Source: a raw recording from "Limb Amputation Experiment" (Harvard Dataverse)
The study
The authors image the ventral nerve cord of living adult flies over days through an implanted dorsal thoracic window. In this experiment ten implanted females were followed: five intact controls and five whose left front leg was amputated at about day 2.

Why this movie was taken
It is one of the five controls; no leg was removed. Genotype Act88F-Rpr/+; iav-Gal4/UAS-GFP. White is GFP in axons of chordotonal (proprioceptive) sensory neurons in the front-leg (T1) region: structure, not activity. Imaging was two-photon, under CO2. Inferred orientation: anterior up, fly's left on image left. 0.472 µm/pixel; field 272 x 181 µm. Frame N is day N after implantation, which was done on the first day of adult life; frames run from 0 to 14.0 days, about daily. Frame 9 is black (no data). Each frame is a standard-deviation projection of a smoothed z-stack (101 planes, 1 µm apart; only 66 on day 8), so depth is lost. Frames were rotated and shifted for alignment; black margins lie outside that day's field. Contrast is fixed (gamma 0.65), detector gain constant, bleaching uncorrected. Daily remounting, bleaching and optical access can change brightness, even on one side, and apparent shape.

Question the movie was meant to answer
With all legs intact, what happens, if anything, to the appearance and brightness of these axons on each side over two weeks?

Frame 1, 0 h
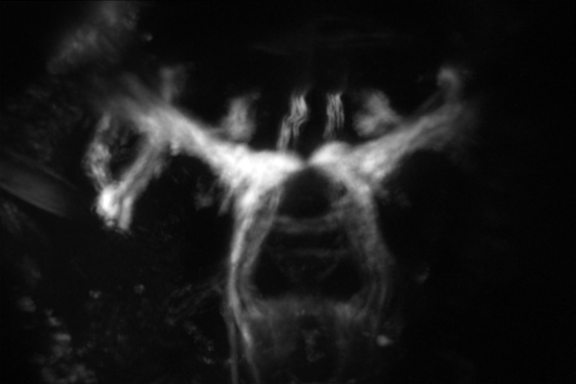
The front-leg chordotonal neurons sense joint position, movement and vibration. Their cell bodies sit out in the leg, and each sends an axon through the leg nerve into the ventral nerve cord. There position- and movement-sensing cells contact local motor-control circuits, while vibration-sensing cells feed pathways to the brain (PMC12048489). Here iav-Gal4 fills the axons with GFP, while Act88F-Rpr kills the flight muscles that would otherwise block the view.

In this first session, a day after implantation, both sensory projections look intact: a thick axon bundle enters from each side and spreads into a dense arbor that nearly meets its partner at the midline. Paired bundles run forward, probably toward the neck and brain. Longitudinal tracts run back toward the other leg segments, joined by faint bridges across the midline. They probably mix front-leg axons with axons from the other legs and the wing, since iav-Gal4 also labels a wing chordotonal organ (PMC12975126). The looped lateral branch on the left may be peripheral nerve or sensory organ. The tracts are continuous, without obvious fragmentation. The left arbor is already about one and a half times as bright as the right, and since no leg was cut this is a baseline asymmetry, perhaps from tilt or optical access.

Axons depend on their cell bodies, so amputation should trigger Wallerian degeneration. This control asks whether uninjured axons keep their form over two weeks of implantation and repeated imaging, and how much their GFP signal drifts on its own.

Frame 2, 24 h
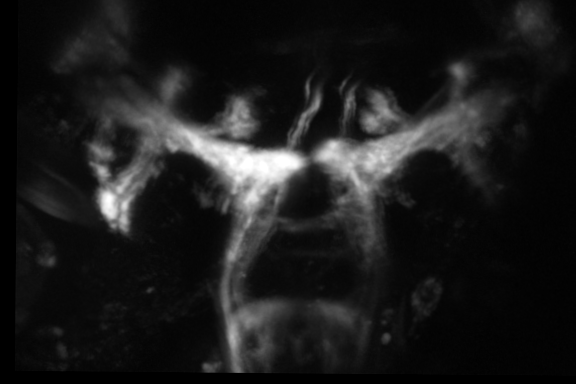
The chordotonal axons on both sides keep their overall form through the first day, so neither implantation nor the first imaging session has triggered obvious degeneration. Each leg projection still runs unbroken from nerve to midline arbor, without the beading or fragmentation expected of dying axons. The amputated group lost a leg at about this session, so these first two sessions are this fly's baseline.

Signal has shifted among parts rather than fallen. The right arbor dims slightly near the midline, the right backward tract fades along its posterior half and the finer rear bridge weakens, while the front bridge holds. Yet the right nerve brightens and can be followed farther outward, into a faint descending branch that roughly mirrors the left loop, while the left nerve dims by about a quarter. The neuropil farther back, probably the middle-leg segment, also comes into clearer view. Gain and loss side by side fit a changed tilt or optical path better than loss of GFP or axons. The branch also suggests that the left loop is normal paired anatomy, previously hidden on the right.

The forward bundles now slant and can be followed slightly farther, although they are still wavy. Axons are unlikely to rewire so uniformly in a day; probably head or neck posture altered their slack, or movement during scanning distorted them.

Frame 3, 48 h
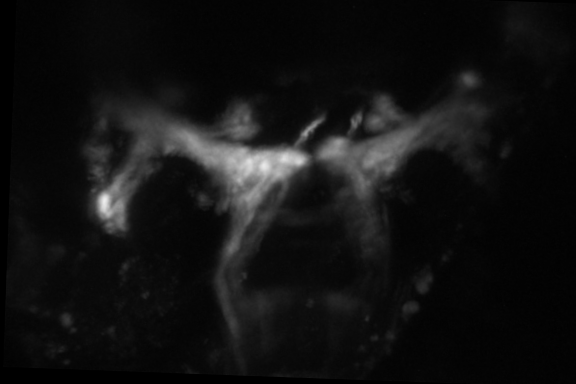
The axons on both sides keep their layout but give a much weaker GFP signal, about a day after the other group lost a leg, so an intact fly can dim this much without injury. Both leg projections still run from nerve to midline arbor with no visible breaks or beading.

The loss is uneven: the left arbor loses over a third of its signal, the right arbor and both nerves about half, and the midline bridges and presumed middle-leg neuropil more still, while the tip of the left lateral loop loses about a third and stays bright. The left arbor is now more than twice as bright as the right. Bleaching or lower GFP levels could contribute, but blurring with patchy loss points more to poorer optical access, perhaps a cloudier window or tissue scattering more light.

The left backward tract, gently bowed a day ago, now bends about ten degrees more sharply partway along, and the forward bundles are visible over half their earlier length and lean more. The continuous axons were probably bent as the cord shifted or shortened with posture at remounting, rather than regrowing along a new path.

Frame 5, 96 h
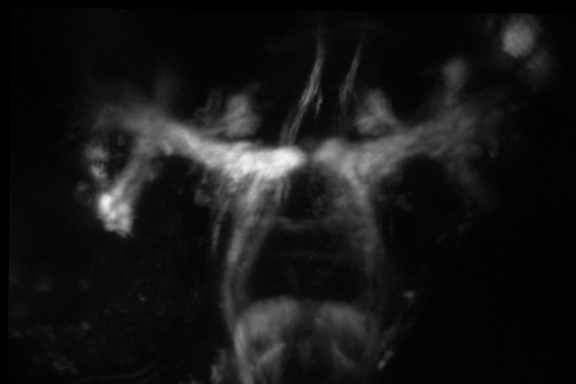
The intact axons have held through day 4, and structures that looked lost have reappeared. On day 3 the outer right nerve faded out and the right backward tract seemed to end partway; by day 4 both can be followed again. The neuropil farther back, probably the middle-leg segment, shows two distinct lobes and is brighter than on day 0. Degenerating axons fragment and are cleared, and a severed tract would be unlikely to regrow along the same path in a day. The axons were therefore probably present but hidden, which strengthens the case for changing optical access. Bleaching alone cannot explain the recovery, although new GFP could add some signal.

The forward bundles, short on day 3, are now visible over more than 50 µm on both sides, about twice as far. The left backward tract, still kinked on day 3, looks somewhat less bent. The matched lengthening of both bundles supports passive repositioning of the cord and neck connective with posture. The right arbor remains less than half as bright as the left without injury, so asymmetry alone is poor evidence of axon loss.

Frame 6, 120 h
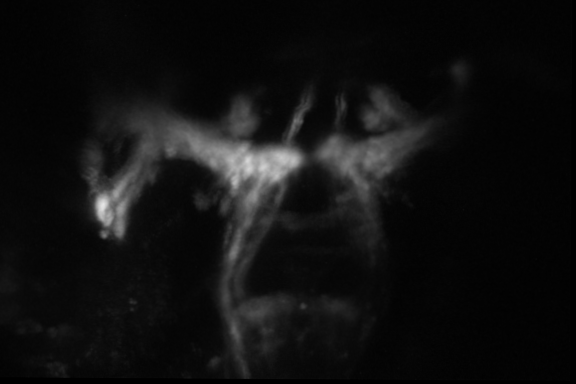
The intact axons still hold their paths on day 5, but the right side is fading from view again, much as it did on day 3. The outer right nerve and its descending branch have nearly vanished, the right backward tract can be followed only partway, and both lobes of the presumed middle-leg neuropil are much dimmer. Because these structures had returned by day 4, they are probably hidden again rather than degenerating, though only later days can confirm it.

The left arbor has dimmed by about a quarter, yet the two main strands of the left backward tract remain continuous and distinct, and the lateral loop's tip stays bright. Such uneven loss argues against bleaching or lower GFP expression as the sole cause.

The forward bundles are visible over only about half the length of a day ago, while the bend of the left tract has barely changed. The two deformations therefore need not move together; the neck connective may shift or leave the imaged volume while the cord itself keeps its shape.

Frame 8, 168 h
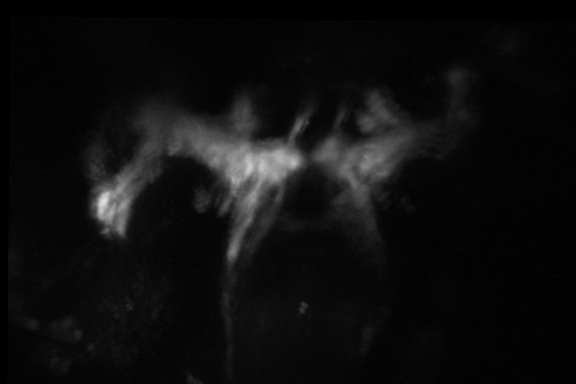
The front-leg projections persist to day 7, but the posterior axons drop from view on both sides, probably because this stack covered only 66 planes instead of 101 and so missed about a third of the usual depth. Day 6 first settled day 5's question: the outer right nerve, its descending branch, the right backward tract and both presumed middle-leg lobes had all returned, so those axons had been hidden.

By day 7 the middle-leg lobes have almost disappeared, the right tract fades partway, and the outer right nerve and descending branch are lost again. The left tract drops abruptly at its bend to a thin, dim strand that runs straight back, as if the main tract dives below the imaged volume while a strand at another depth stays in it. Both front-leg arbors remain clear, about 15% dimmer, so general bleaching or GFP loss fits poorly. Tilt or scattering tissue could add to the loss. Simultaneous degeneration of axons on both sides is possible but much less likely, as no beading or fragments are seen; their return would exclude it.

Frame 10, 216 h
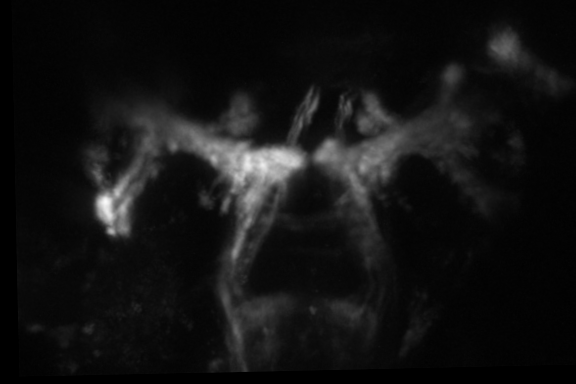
The posterior axons were hidden at 168 h, not lost: by 216 h they are visible again on both sides, the test set in the last note. The left backward tract continues past its bend to the edge of the field, separate thin strands of the right tract reach back to the presumed middle-leg segment, and both lobes there have returned, with about five times the signal. Axons that had degenerated would be very unlikely to restore this same layout in two days, so bulk loss is effectively excluded, though loss of a few axons could go unnoticed.

The outer right nerve and its descending branch are clearer too, and a bright structure farther out, glimpsed on days 1, 4 and 6, is back in view; it is probably peripheral nerve or sensory organ. Meanwhile both front-leg arbors brighten by only about a quarter. A full-depth stack, perhaps with better optical access, explains this mixture better than more GFP, which should raise all parts alike. The left tract's inner strand looks granular but remains continuous, so this is not convincing beading. The right arbor remains less than half as bright as the left without injury.

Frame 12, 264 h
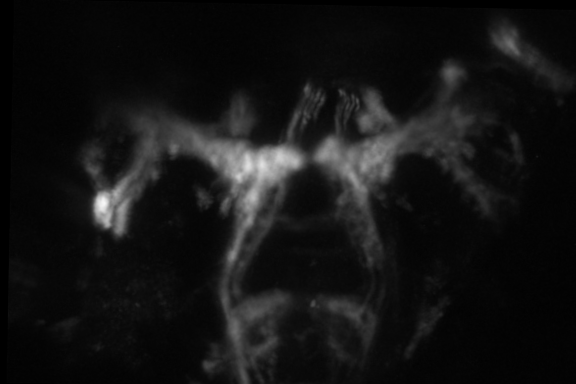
The uninjured axons are still continuous on day 11, and the two sides have become less unequal. Little changed by day 10, when separate strands of the right backward tract could still be followed to the presumed middle-leg segment. By day 11 axons there outline looped neuropil on both sides, with the larger gain on the right, and the right nerve and descending branch are slightly brighter. Meanwhile the left nerve dims by about a third and the left arbor by about a tenth, so the left arbor's lead over the right falls from more than twofold to less than twofold. Opposite shifts on the two sides fit a small change in tilt or optical path better than a gain or loss of GFP, and the narrowed asymmetry argues against progressive right-sided axon loss.

The left tract's inner strand, granular on day 9, looks smoother and unbroken, which weakens beading as an explanation. The forward bundles, already kinked on day 10, now show several parallel strands with matching kinks near their ends. Such matched kinks probably reflect slack or movement during scanning, rather than sprouting of new axons.

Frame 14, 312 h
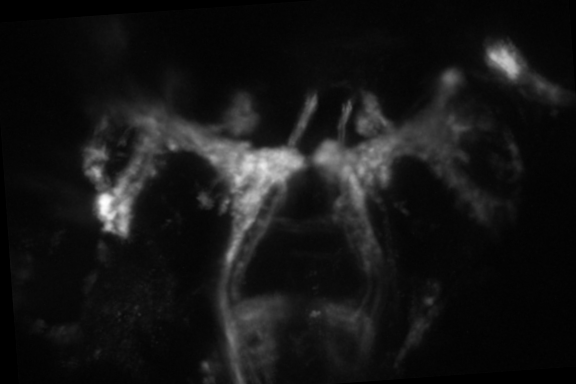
The uninjured axons remain continuous on both sides at day 13, with no clear sign of degeneration. On day 12 the right backward tract blurred, and a faint strand lateral to it, possibly peripheral nerve, almost disappeared. By day 13 that strand is back and separate fibres of the right tract can be seen again, so this was another lapse in visibility, not axon loss.

Both arbors now show finer texture, and the right arbor and descending branch are as clear as the left-side structures. The outer limb of the left lateral loop, which brightened on day 12, is brighter still, and the structure beyond the right nerve has doubled in signal since day 11. The presumed middle-leg neuropil keeps roughly its day-11 signal, although its loops are less distinct. One cell-wide change in GFP would not readily produce this mixture; local differences in focus and scattering probably do. The grain in the arbors is not convincing beading, since their nerves and backward tracts stay unbroken.

The forward bundles shortened on day 12, then reappeared straighter by day 13 without their matched kinks, which supports slack or scanning movement over sprouting.

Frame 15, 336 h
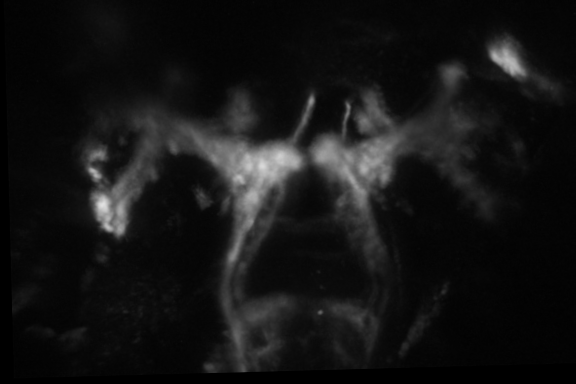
The intact axons end the two weeks with the layout they had on day 0: on both sides the leg nerve still runs into an arbor near the midline, and the backward tracts continue to the presumed middle-leg segment. Since day 13 the left nerve has dimmed by over a quarter and the left arbor slightly, losing much of its fine texture, while the right arbor has brightened by about a fifth. The left arbor is still about one and a half times as bright as the right, close to its lead on day 0. The smoothing of the left grain further weakens beading as its cause.

The outer limb of the left loop is at its patchiest, though it was already patchy on days 1, 4 and 13. Local fragmentation cannot be excluded, as no later day tests it, but a limb in uneven focus is likelier, as neighbouring structures are blurred.

In this fly, then, uninjured axons persist while their brightness drifts unevenly, with no sustained one-sided loss of an arbor. One-day dimming is therefore weak evidence of degeneration. Even lasting dimming needs care: in another intact control, one outer nerve faded by 48 h and stayed nearly invisible to two weeks, while its arbor dimmed about tenfold and then recovered to about half. Loss of nerve and arbor signal together that never reverses would be stronger. Subtle loss of single axons could still be missed.

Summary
Front-leg chordotonal neurons sense joint position, movement and vibration, and send axons from the leg to the ventral nerve cord. Here GFP shows their structure, not whether they are signalling. At 0 h, a day after implantation, thick axon bundles enter from both legs, form dense arbors near the midline and continue into forward and backward tracts. The backward tracts probably also carry axons from other legs and the wing. This layout persists to 336 h.

Visibility changes unevenly. By 48 h the left arbor has lost over a third of its signal, the right arbor about half and the midline bridges more. The outer right nerve vanishes and returns repeatedly. At 168 h the posterior axons nearly disappear on both sides, probably mainly because that day's stack was a third shallower; by 216 h they are back along the same paths, and at 264 h both presumed middle-leg neuropils are distinct. Severed axons would be very unlikely to restore this layout so quickly, so these axons were hidden by missing depth, tilt or scattering. The left tract's bend varies by only about ten degrees, probably as the cord shifts with posture. At 336 h the main nerves, arbors and tracts remain, with no convincing beading.

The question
The movie answers this partly. It is clear on gross form: both projections at 336 h match those at 0 h. Form alone is a weak test, however, because in two amputated flies the cut side's nerve and arbor also stay traceable while fading, to about a tenth and a fifth of their first signal. Brightness is less clear. Here both arbors end at about 60% of their 0 h signal, with most of the drop between 24 and 48 h and uneven fluctuations afterwards. The outer nerves dim more, the left to about a quarter and the right to about half. The left arbor is always brighter: its lead grows from about 1.5-fold to over twofold by 120 h, then returns to about 1.5-fold at 336 h, so no sustained one-sided decline of an arbor develops. Bleaching or lower GFP expression could contribute to the overall dimming, but neither explains the reversible local changes. One fly cannot define normal variability. Another intact control loses sight of one outer nerve from 48 h to the end, while its arbor fades and partly recovers. Loss of single axons could be missed.

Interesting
1. The midline bridges partly recover at 96 h but stay faint at 264 and 336 h, at about 40% of their 0 h signal against 60% for the arbors, although the presumed middle-leg neuropil is better defined than at 0 h. The bridge region also falls to about half in two other intact flies. Crossing axons may lose GFP or be refined in early adulthood, or may simply lie in a less accessible plane; the partial recovery favours access. Low confidence. Test: count crossing axons in cleared cords from day-0 and day-14 flies, with and without implants.

2. The left lateral loop's tip stays bright, and its outer limb, patchy on several days, is patchiest at 336 h. This could be local fragmentation of peripheral axons, or labelled sensory-organ cells unevenly in focus. Other intact flies show a similar granular loop, so the second seems likelier. Low confidence. Test: inspect the raw stack, image on later days, and stain for neuronal membrane and cell bodies.

3. The forward bundles change between wavy and straight, and the visible length of both varies together, from under 20 µm at 48 h to over 50 µm at 96 h. They may carry slack that accommodates neck movement, although scanning motion could make the kinks. Moderate confidence in passive deformation, low in functional slack. Test: image rapidly at controlled head angles.

